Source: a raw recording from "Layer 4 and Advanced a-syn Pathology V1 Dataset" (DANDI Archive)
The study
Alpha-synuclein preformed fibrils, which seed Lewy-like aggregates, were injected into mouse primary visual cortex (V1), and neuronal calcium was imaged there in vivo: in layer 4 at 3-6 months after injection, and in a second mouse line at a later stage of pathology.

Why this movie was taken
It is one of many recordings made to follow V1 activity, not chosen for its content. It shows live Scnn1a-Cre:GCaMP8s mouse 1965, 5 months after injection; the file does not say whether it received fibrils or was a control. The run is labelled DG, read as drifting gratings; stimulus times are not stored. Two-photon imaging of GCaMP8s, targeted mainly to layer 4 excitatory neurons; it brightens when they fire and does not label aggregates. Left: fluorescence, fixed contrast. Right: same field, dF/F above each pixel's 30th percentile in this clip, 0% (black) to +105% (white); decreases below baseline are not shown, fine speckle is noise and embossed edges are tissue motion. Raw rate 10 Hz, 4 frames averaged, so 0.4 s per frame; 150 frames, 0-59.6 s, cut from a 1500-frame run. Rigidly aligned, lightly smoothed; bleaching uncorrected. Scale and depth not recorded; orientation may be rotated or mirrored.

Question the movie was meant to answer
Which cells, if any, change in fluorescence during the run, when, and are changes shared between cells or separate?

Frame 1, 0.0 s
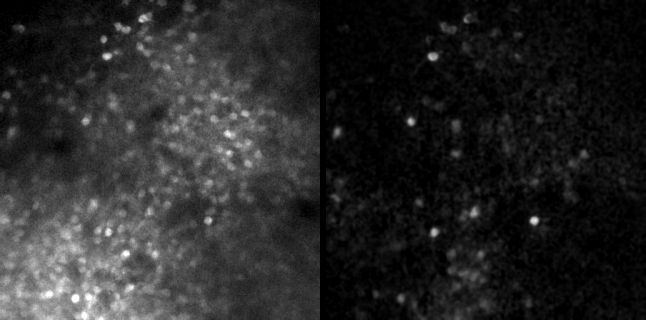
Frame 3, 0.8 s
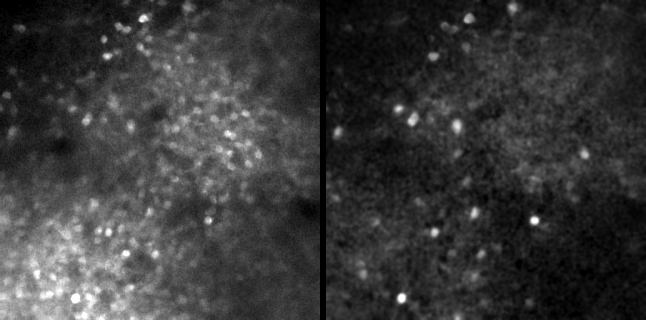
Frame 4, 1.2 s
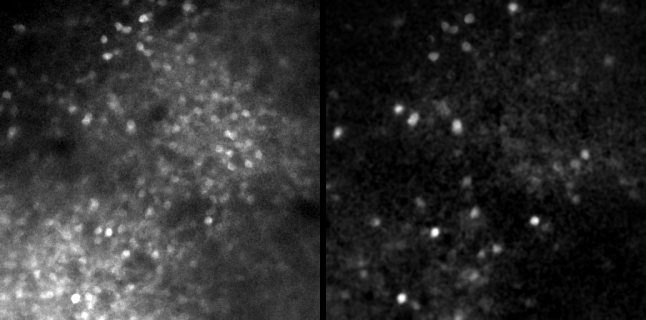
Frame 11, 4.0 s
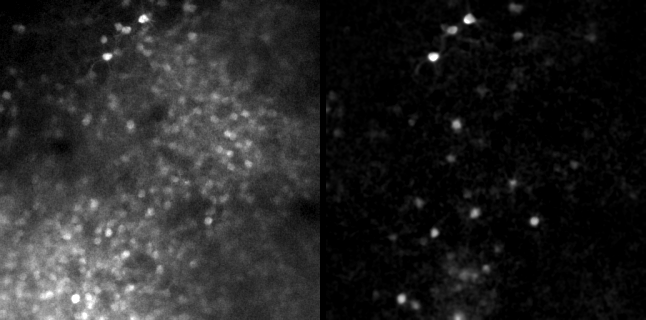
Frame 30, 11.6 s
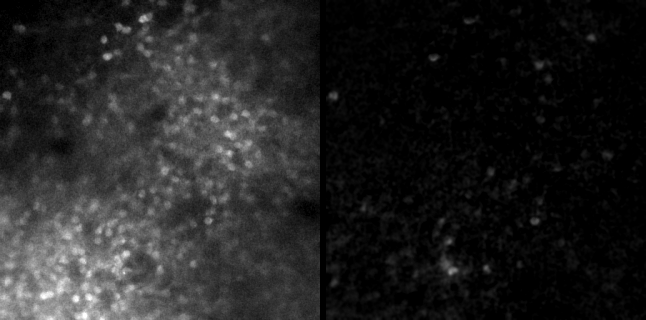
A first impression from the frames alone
The opening set of active neurons appears to return about 30 s and 46 s later. Seen: matching positions across the sheets, the soma right of centre, the lower-edge soma and a left-of-centre soma are active in the opening seconds, again at 30.0-30.4 s and again at 46.4 s. At 30.0 s they are joined by the lower soma and the tapered cell, which were also active at 0.8-4 s. The notes describe each lull as giving way to a partly different set, but do not say that one set returns. Inference: this could be a recurring ensemble, driven by a repeated grating direction, a recurring internal state or recurrent layer 4 excitation. Members differ in timing; the soma right of centre peaks at 32-36 s, after most of the others fade. Return to one imaging depth is the main alternative.

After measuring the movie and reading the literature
Five early-active visual cortex neurons fire again together
Five of five chosen neurons active at the start of the clip are active together again 30 seconds later and three of the five at 46 seconds, but most of the wider starting group does not return beyond what chance allows.

The strongest test against a recurring ensemble comes first. When the five neurons picked by eye are left out, the opening group and the 30-second group share 9 of 192 cells, against 6.3 expected if each cell merely keeps its own activity rate (P=0.125; 0.51 after correction for six bouts). Counting only fresh onsets, all cells included, gives 8 against 5.6 (P=0.16) [36]. Most of the opening population does not demonstrably return.

The narrower observation is sound. All five named cells are bright in the opening seconds, near baseline at 28.8 s, and together again at 30.0-30.8 s, the only later frames with five of five. At 46.4 s three of five are active [33, 36]. They do not act as one unit: the lower and tapered cells also fire at 13-16 s, the left-of-centre cell at 18-26 s, and the right cell peaks at 32-36 s [33]. Seven of 198 cells take part in the opening, at 30 s and at 43-47 s, against 3.0 expected (P=0.007), but leaving out the chosen cells this becomes 4 against 1.7 (P=0.069) [36].

Could imaging or processing make it? Similarity of the whole field to the opening follows the background image (r=0.97) and shrinks to about 0.1 once slow change is removed [18]. In same-plane frames alone, 30.0 s does not stand out [19]. A shift of 0.3-0.4 pixel and a field-wide brightening occur just as the first cells rise, and the 46-second event also overlaps image movement [36]. Yet the lower and tapered cells rise most between 29.6 and 30.0 s, when lateral shift is at most 0.1 pixel, and wider regions still show it. A joint rise of four cells this large occurs nowhere else later in the clip [36]. I therefore read the 30-second events as largely real, and the 46-second ones with less confidence. Averaging four raw frames hides onset order below 0.4 s and cannot create separate cells. The baseline is each pixel's 30th percentile within this 60 s clip, so amplitudes, and the number of repeats in the 150 s run, depend on the excerpt.

The five other movies contain isolated matching bouts, but few more than chance [24]. Nothing was seen of the cause: a repeated grating direction, shared arousal or recurrent excitation are inferences, since stimulus times and behaviour are missing. The mouse's treatment is unknown, so nothing bears on alpha-synuclein.

Recurring V1 ensembles during gratings and at rest are established in layer 2/3 [26]; what is left is a single small layer 4 example. No source paper was found, and the record holds no analysis [2]. I judge it real for a handful of cells, unproven for the population, and ordinary.

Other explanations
1) Focal-plane or motion artefact makes most of the five-cell return: about 12%. For: opening similarity tracks background similarity, r=0.97 [18]; shift and brightening step at 28.8-29.2 s [36]; 46.0-46.8 s also coincides with a shift, brightening and the start of a background change [36]; 20th-percentile images of 29-35 s and 43-46 s match 0-12 s (0.978, 0.974) better than 50-59 s does (0.944) [25]. Against: the tapered and lower cells' late rise, large-ROI values, low signal at 10-12.8 s for most, and no comparable joint rise at the other motion episodes [18, 36]. For the field-wide similarity curve, slow plane or activity change is the likely explanation. The background proxy may itself contain activity (cell-background r 0.52-0.91 in other movies) [24].
2) Chance coincidence of often-active cells, picked by eye: about 20%. For: leave-five-out and onset tests are non-significant [36]. Against: joint rise at 30.0 s stands alone; triple overlap 7 vs 3.0, P=0.007 [36].
3) Repeated grating direction, or 4) arousal or locomotion: each plausible if the return is real; untestable here.
5) Specific recurrent layer 4 ensemble: about 4%; nothing separates it from shared drive.
6) Neuropil: unlikely; transients survive local subtraction [33]; with spatially stratified permutation 13 vs 7.9, P=0.021 [23].

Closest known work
PMC8376248 (opened, passages [26]) is nearest: neuronal ensembles recurring in awake mouse V1, spontaneously and during a repeated drifting grating, tested against shuffles and over weeks. Same: sets of V1 cells active together more than once. Differs: layer 2/3, many repeats, known stimuli, planes merged over depth. Left as new: only one example in layer 4, in a mouse of unknown treatment.
PMC6971207 (opened, passages [35]): calcium imaging of Scnn1a-Cre layer 4 V1 neurons responding to repeated phase-reversing stimuli; one-photon endoscope; no ensemble recurrence in the passages read.
PMC8643497 (opened, passages [30]): fibril-seeded mice, layer 2/3 somatosensory cortex, greater pair correlation during whisking; no recurring sets in the passages read.
PMC7318612 (opened, passages [32]): axial motion gives false V1 signals, less so at somata than boutons.
PMC4338011, PMC7092962: abstract openings only; V1 ensemble patterns under anaesthesia; layer 4 responsiveness.

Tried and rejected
Corrections to my first version: I had called in-plane shift steady and the cells nearly silent at 10-13 s; a check shows a 0.3-0.4 px step at 28.8-29.2 s and the right cell at 21% (max 33%).
Independent-shift null for population similarity [12]: too lenient, ignores slow drift. Among all possible template epochs the opening's later match ranks 99th percentile raw, but 53rd after linear detrending and 77th after full regression [18].
Full regression moves the best match to 41-44 s and makes 14.0 s negative (-0.35) [18]; it may remove real activity.
Same-plane frames only: similarity at 30.0 s is 0.00 raw (frame-wise 95% null level -0.034, maximum level 0.06; no frame passes the latter) and 0.00 after regression, where 32.8 s (0.46) and 44.0 s (0.39) pass the maximum level of 0.164 and 30.0 s does not [19].
Other bouts: opening x 13-16 s 22 vs 15.7, P=0.017 (6 vs 7.3 at the strict threshold); x 34 s 4 vs 8.5; x 43-47 s 19 vs 15.7, P=0.15 (12 vs 6.7, P=0.002 strict) [23]; x 46 s alone 2 vs 1.7, with a raised baseline [19].
A 15-s cycle: not supported, 13-16 s and 43-47 s share 8 against 13.1 expected [23].
One run gave no output and was redone [20-22, 24].
Not possible: grating alignment, behaviour, a true depth reference, the 900 raw frames outside this clip.

